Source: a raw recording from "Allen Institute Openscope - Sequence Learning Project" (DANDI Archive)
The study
Head-fixed mice on a running wheel passively watch three 2 s greyscale natural movie clips (A, B, C) while two-photon microscopy images visual cortical areas. It asks whether cortical neurons come to predict a learned sequence, and whether this is common to several areas.

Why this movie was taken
One recording of many, not chosen for its content. It is from a training session (one earlier on record), 3 min in, A-B-C repeats 33-43 of 500. Awake female mouse 677038, 103 days, Cux2-CreERT2;Camk2a-tTA;Ai93; GCaMP6f in upper-layer excitatory neurons brightens when a cell fires. Primary visual cortex, one plane 181 µm deep. Left: fluorescence. Right: same field as dF/F over each pixel's median in this clip, 0% black to +33% white; flickering speckle is noise. 142 frames, about 0.42 s apart (4 raw frames averaged), 0-59.25 s; 1.19 µm/pixel. Clips run back to back: A starts at 2.8 s and about every 6 s after, B 2 s later, C 4 s later. Mean running speed (cm/s): 31 at 0-3 s, 0-2 until 18 s, 38 then 14 until 24 s, 22-73 afterwards. Motion-corrected by the authors, cropped, shrunk, smoothed; brief events are blurred.

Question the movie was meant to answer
Which cells, if any, change brightness, when, and is there any relation to the clips or running?

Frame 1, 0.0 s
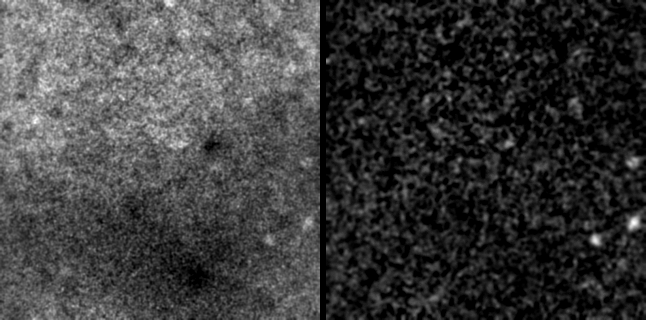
This is layer 2/3 of primary visual cortex, where excitatory pyramidal neurons receive visual drive largely through layer 4, along with recurrent and feedback input. Spikes open voltage-gated calcium channels, and the calcium brightens GCaMP6f within about a tenth of a second; in other work the signal fades over several hundred milliseconds, so each frame reports recent spiking rather than single spikes. Upper-layer neurons typically fire sparsely, each preferring particular image features. Running usually raises the gain of many of them, through arousal, neuromodulators and local inhibitory circuits. After one earlier training session and some 33 further repeats of A-B-C today, the experiment asks whether neurons follow the clips themselves, their learned order, or the animal's movement.

The mouse is now running fast, a little past the middle of clip B. Most of the population is near baseline: the fluorescence is mainly diffuse, probably from neuropil, and dF/F is mostly speckle, including in the close-up. Two compact, soma-sized sites at one side of the field are clearly above their medians, with a fainter one nearby, so a few neurons have probably just fired. The dark patches are probably blood vessels or their shadows, where little signal is collected. One frame cannot separate clip B from running as the cause.

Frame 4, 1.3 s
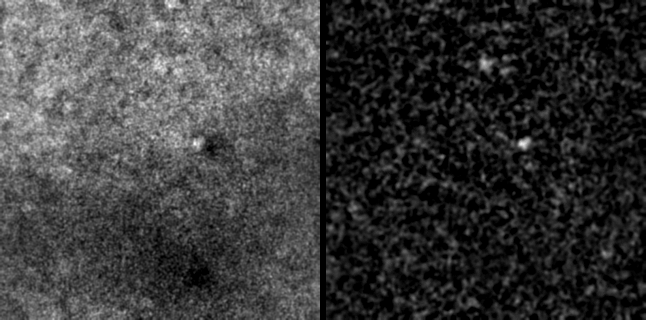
The active set of neurons turns over within about a second, as expected if pyramidal cells fire short, sparse bursts to successive features of the movie. Late in clip B, at 0.4 s, the cells that were lit at the start are still above baseline, two of them now weaker, and several more join them, including one bright soma mid-field and one near a corner. By 0.8 s, as B gives way to C, nearly all have faded, which fits GCaMP6f's rapid decay once spiking stops. A different cell is bright at that moment, and by 1.3 s it too is quiet, while a neuron beside the small dark vessel and a weaker one farther away have brightened.

The mouse runs fast throughout, so running could raise gain but does not by itself explain why different cells take turns. Changing visual input is the likelier driver, though spontaneous firing or small axial brain movement remains possible. Recurrence of these cells at the same clip phase, near 6.4 and 7.3 s with the mouse nearly still, would favour the movie.

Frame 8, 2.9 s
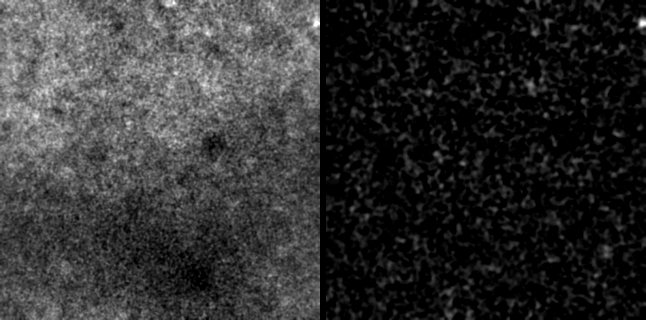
Pyramidal cells keep firing one after another as clip C plays, with little overlap. The neuron beside the small vessel is nearly quiet by 1.7 s, when another cell brightens compactly near a diffuse, weak site that was already active at 1.3 s. A third neuron, barely raised at 2.1 s, gives the strongest transient so far at 2.5 s, about 1.7 s into C and near the top of the dF/F scale, then falls almost to baseline by 2.9 s. That suggests a short burst; the surrounding tissue keeps its detail, so a shift out of the focal plane is unlikely.

At 2.9 s a neuron at the field's edge lights up. This is so close to the C-to-A switch that late C, the onset of A, or anticipation of A could each explain it.

Diffuse signal dips across the field around 2.5 s. The loss is as large in absolute terms in dim, shaded tissue as in bright tissue, which fits less stray screen light better than quieter neuropil, whose loss should scale with local indicator fluorescence. Repeats near 8.5 and 8.9 s, with the mouse nearly still, will test clip locking.

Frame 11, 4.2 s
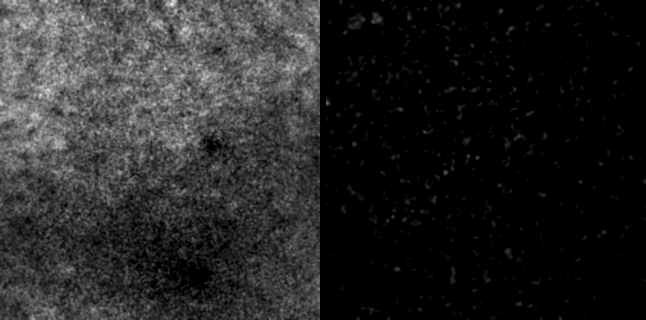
The population goes quiet as the mouse stops running, near the start of clip A. The neuron at the field's edge weakens by 3.4 s and is gone by 3.8 s, consistent with a short burst that ended. No comparably strong transient replaces it. At 4.2 s two neighbouring cells near a corner rise faintly, with ring-like outlines that fit GCaMP6f filling cytoplasm around a dark nucleus, so they may be starting to respond to late A.

The diffuse signal also sinks, with most tissue now below its clip median. Stopping could contribute by withdrawing locomotion-related gain: in other work, locomotion enlarges the calcium transients of layer 2/3 excitatory neurons during visual stimulation (PMC5030095). However, dim tissue loses nearly as much as bright tissue in absolute terms, which points mainly to a change in stray screen light during A. The vessel stays in place and the tissue keeps its detail, so a posture-related focal shift is not needed. Clip A may also drive few of these cells. Clip onset and stopping nearly coincide; the next A, from about 8.8 s, comes without that transition and can help separate them.

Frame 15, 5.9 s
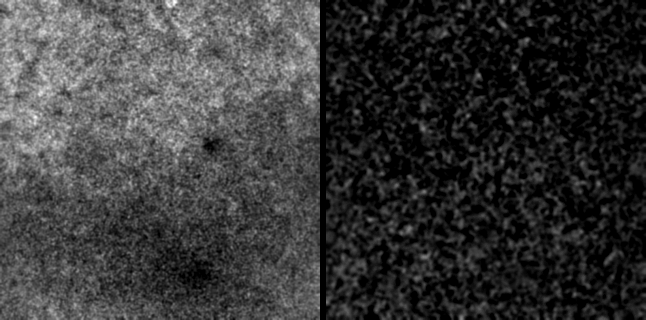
The diffuse signal recovers while the mouse stays still, without any clear burst from individual neurons. Most tissue is still below its median at 4.6 s, late in clip A. It begins to rise by 5.0 s, just after B starts, and is near median across the field by 5.5 s, where it stays. The two faint corner cells are gone by 4.6 s, so they gave no sustained response to A.

Recovery without renewed running argues that loss of locomotion gain did not keep the signal low. The rise is the same absolute size in dim and bright tissue, as expected if B puts more stray light onto the detector; a smaller neuropil response to B could be mixed in. Neither vessels nor tissue shift measurably, so the brain settling after the stop is a weak explanation, and a change in blood volume would not be expected to add the same amount everywhere.

At 5.9 s, nearly the same phase of B as the first frame, no soma is clearly lit as the early pair was. Those cells may need running-related gain, or were not locked to B; one repeat cannot decide.

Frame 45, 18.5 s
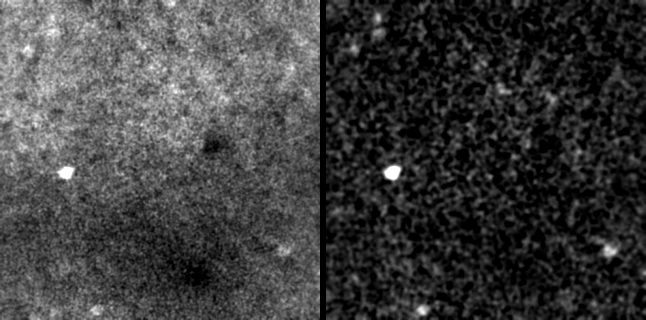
One pyramidal neuron now repeats its response late in clip C whether the mouse runs or stands still, the clearest clip locking so far. The cell that burst at 2.5 s during fast running fires again at 8.4 s and most strongly at 14.3 s, each about 1.5-1.7 s into C, and stays bright at 14.7 s. Running is therefore not required for its burst. The phase fits an image feature late in C, though anticipation of A would look the same while the order is fixed.

By 15.5 s, in A, it has given way to other scattered cells, the strongest at the field's border. At 16.4 s a neighbouring pair is among several active cells, fading by 16.8 s. Late A brought no such burst at 4.6 s, so those responses vary between repeats or are not clip-locked.

At 18.5 s, just after running resumes, a different neuron saturates and several others brighten weakly. At 12.6 s, almost the same phase of B, no soma was clearly lit, so B alone is not sufficient; locomotion-related gain probably helps, though spontaneous firing remains possible.

Diffuse signal is back near median by 17.6 s, early in B as at 5.5 s and before the reported running, but is low late in B at 12.6 s. It therefore follows clip phase rather than running.

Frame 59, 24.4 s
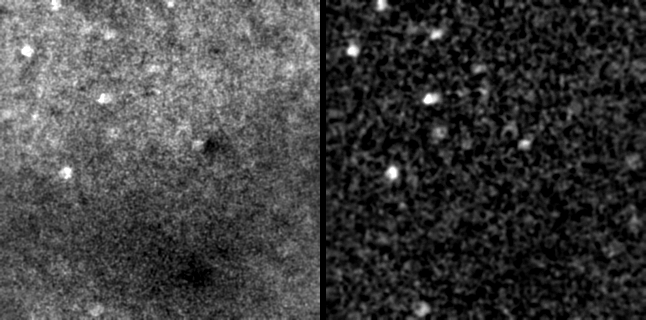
Several neurons now recur at fixed clip phases, so pyramidal cells are dividing the movie between them. The late-C cell fires again at 20.2-20.6 s, its fourth C in a row. At 22.3 s, late in A, two somata are bright, one of which was active at the same phase at 16.4 s. A pair beside the field's edge at 23.5 s, early in B, is the pair lit in mid-B in the first frame, so its phase is looser.

Late B also recruits some of the same cells. The neuron that saturated at 18.5 s fades through C and is bright again at 24.4 s, nearly the same phase of B. Two cells weakly active at 18.5 s also recur, one brighter and one weaker, alongside new partners including the neuron beside the small vessel. The strongest cell, however, saturates early in A at 21.4 s, so it is not selective for B. Both late-B moments also follow a rise in running, which may help explain why 12.6 s was silent.

Diffuse signal sinks in late C, steps up as A begins, is lowest at the end of A around 22.5 s, and returns near median early in B at 23.5 s. The mouse is running, so stopping is not needed for the dip, and dim tissue changes nearly as much as bright tissue, favouring stray screen light. Two somata stay bright at the low point, so cell bursts are separate from it.

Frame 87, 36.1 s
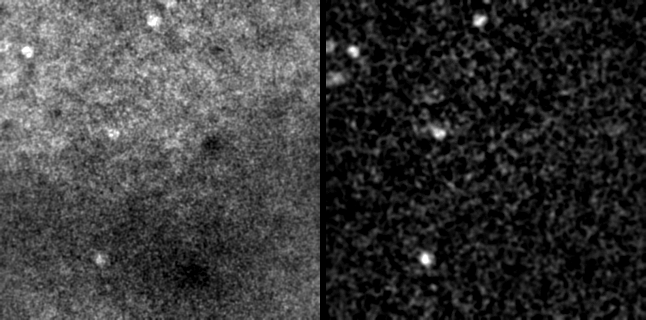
Different pyramidal neurons now mark different moments of the sequence on successive repeats. One near the edge of the field prefers late B, firing at 24.4, 30.3 and 36.1 s; it is weaker late in C at 32.4 s, so B is its preference rather than its only trigger. A second cell begins earlier in B, from 29.4 and 35.7 s, and overlaps with it. It was silent in every earlier B, so something beyond the clip, probably gain or network state, has brought it into play. A third cell, weak at 24.4 s, returns at 36.1 s.

The strongest late-B cell of 24.4 s is silent at 30.3 and 36.1 s but fires early in A at 27.3 and 33.2 s, as at 21.4 s, so A is its more reliable phase. A soma at the field's border joins it slightly later in both A clips. The late-C cell continues at 26.5 and 32.4 s, and the two late-A cells of 22.3 s fire together again at 28.2 s, but neither responds clearly near 34 s. Timing is thus held more tightly than response strength.

Diffuse signal again falls through C, is lowest at the end of A around 34.5-34.9 s after a partial rebound, and recovers in B, which strengthens clip-linked modulation over stopping.

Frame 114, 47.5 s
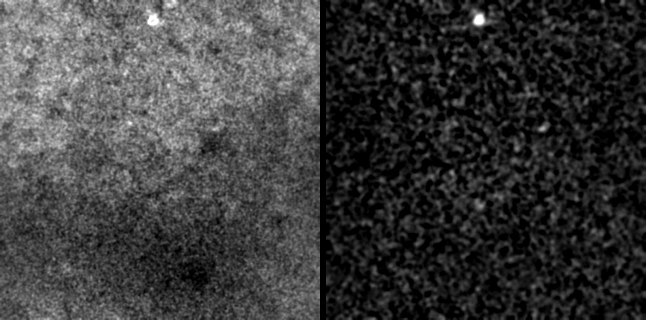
The early-to-mid-B neuron fires in its third and fourth consecutive B clips, but the late-B neuron near another edge falls behind. The early-to-mid-B cell, which joined the late-B cell at 30.3 and 36.1 s, is strong at 41.6 and 47.5 s, about 0.6-0.7 s into B, is weaker by 42.4 s and has faded as C begins. The late-B cell is barely raised at 42.4 s, so neighbours sharing a clip can change strength independently.

Other neurons keep their phases. The late-C cell is weak at 38.2 s but strong at 44.5 s, and the two late-A cells saturate together at 40.3 s after skipping a repeat. The A-locked cell is weak at 39.5 s and stronger at 45.4 s, with added late-B responses at 36.6 and 42.4 s. Its adjacent neighbour bursts late in C at 44.5 s, so nearby cells differ in timing. The mouse runs throughout, so running alone cannot set this order.

Diffuse signal repeats its low in late A and recovery in B, and also drops in the last few tenths of a second of B, before C begins, then partly rebounds. This tracks a change within the clip rather than the B-to-C switch, and the drop is similar in dim and bright tissue, so stray screen light is the better explanation.

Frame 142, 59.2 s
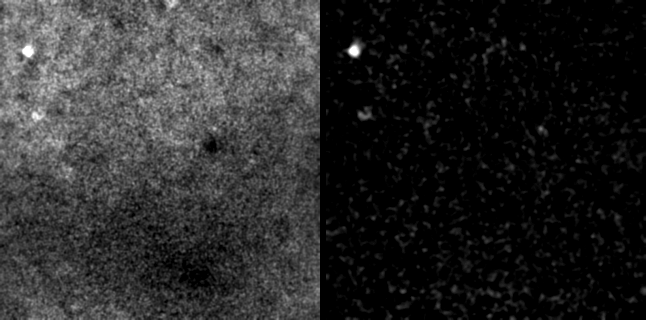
The early-to-mid-B neuron nearly skips a repeat after four strong ones: it is silent at 53.4 s, reaches only a weak signal at 53.8 s and is silent again by 54.2 s. Running continues, so stopping does not explain the failure; its gain or recurrent input has probably changed. The separate late-B neuron fires strongly at 54.6 s, then again around 58.8-59.2 s, at the A-to-B switch, so its own phase is loose.

Other cells are steadier. The late-C neuron fires at 50.4 and 56.3 s, so it has now responded in all ten C clips, one of them weakly. The A-locked neuron saturates at 51.3-51.7 s and again at 57.1-57.6 s, weakens by 58.0 s and is gone by 58.4 s, and the border soma follows in both A clips. A neuron silent in the early repeats now fires in C at 49.6 and 55.5 s, as at 43.7 s. The neuron beside the small vessel bursts early in C at 55.5 s, close to its phase at 1.3 s, although it also fired in late B.

Diffuse signal again drops near the end of B and is lowest late in A, by similar amounts in dim and bright tissue, as stray screen light would be. Ten repeats show clear clip timing in several cells, but cannot show sequence prediction.

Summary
In layer 2/3 of mouse V1, sparsely firing pyramidal neurons take turns marking moments of the movie. Their spikes admit calcium and brighten GCaMP6f, while visual drive, recurrent input and behavioural state set their gain. Groups of somata light for about a second or less, many of them at the same clip phase on successive repeats.

One neuron fires 1.3-1.7 s into C on all ten repeats, weakly at 38.2 s, whether the mouse runs or stands still. Another, silent until 18.5 s, then fires early in every A (21.4, 27.3, 33.2, 39.5 weakly, 45.4, 51.7 and 57.6 s), with late-B bursts near 18.5, 24.4, 36.6 and 42.4 s. A soma at the border fires in seven of ten A clips, the first at 15.5 s with the mouse still. Two cells prefer late A, one early-to-mid B and one late B.

Diffuse signal is lowest at the end of A and recovers in B. It changes by about the same absolute amount in dim and bright tissue, so stray screen light probably dominates, with some neuropil activity possible.

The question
Largely answered for clips. At least seven neurons recur at a clip phase more tightly than chance (each p below 0.001 when repeat timing is shuffled). Responses still fail: the early-to-mid-B cell is silent in five B clips, strong in four, then weak, and both late-A cells miss the A near 34 s.

Running does not set the timing and is not required for the late-C cell. Most other locked cells became active only from about 15-29 s, around or after running resumed, so running gain and elapsed time remain confounded. Learned prediction is untested in this recording.

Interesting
1. The A-locked neuron has two phases, A reliable and late B intermittent. The clips may share a feature in its receptive field, with B nearer threshold. The phases are fairly certain; the cause is a guess. Map its receptive field and play A and B alone.

2. The late-C neuron fires just before A, as an anticipating cell would. In this mouse's later random-order recording, the matched soma is weaker but still responds best late in C, including when grey or another C follows; the two late-A cells also keep their phase after varied clips. Image content is therefore more likely than prediction. Confidence is moderate, because identity rests on position and few trials. In other work, sequence training raised layer 2/3 V1 activity when an expected element was omitted (PMC10849505), so omitting A over many trials would be the test.

3. Cells enter and leave the responding group over tens of seconds while their timing holds. In a later session with the mouse still, the soma matching the A-locked cell fires in six A clips and is then silent for four, so running is not needed for its A response or for such switches. Slow arousal or network state may set gain; small focal change is possible. Other work finds natural-movie episodes in V1 precise in time but unstable in gain across weeks (PMC8397750). Track pupil size with volumetric imaging over all 500 repeats.

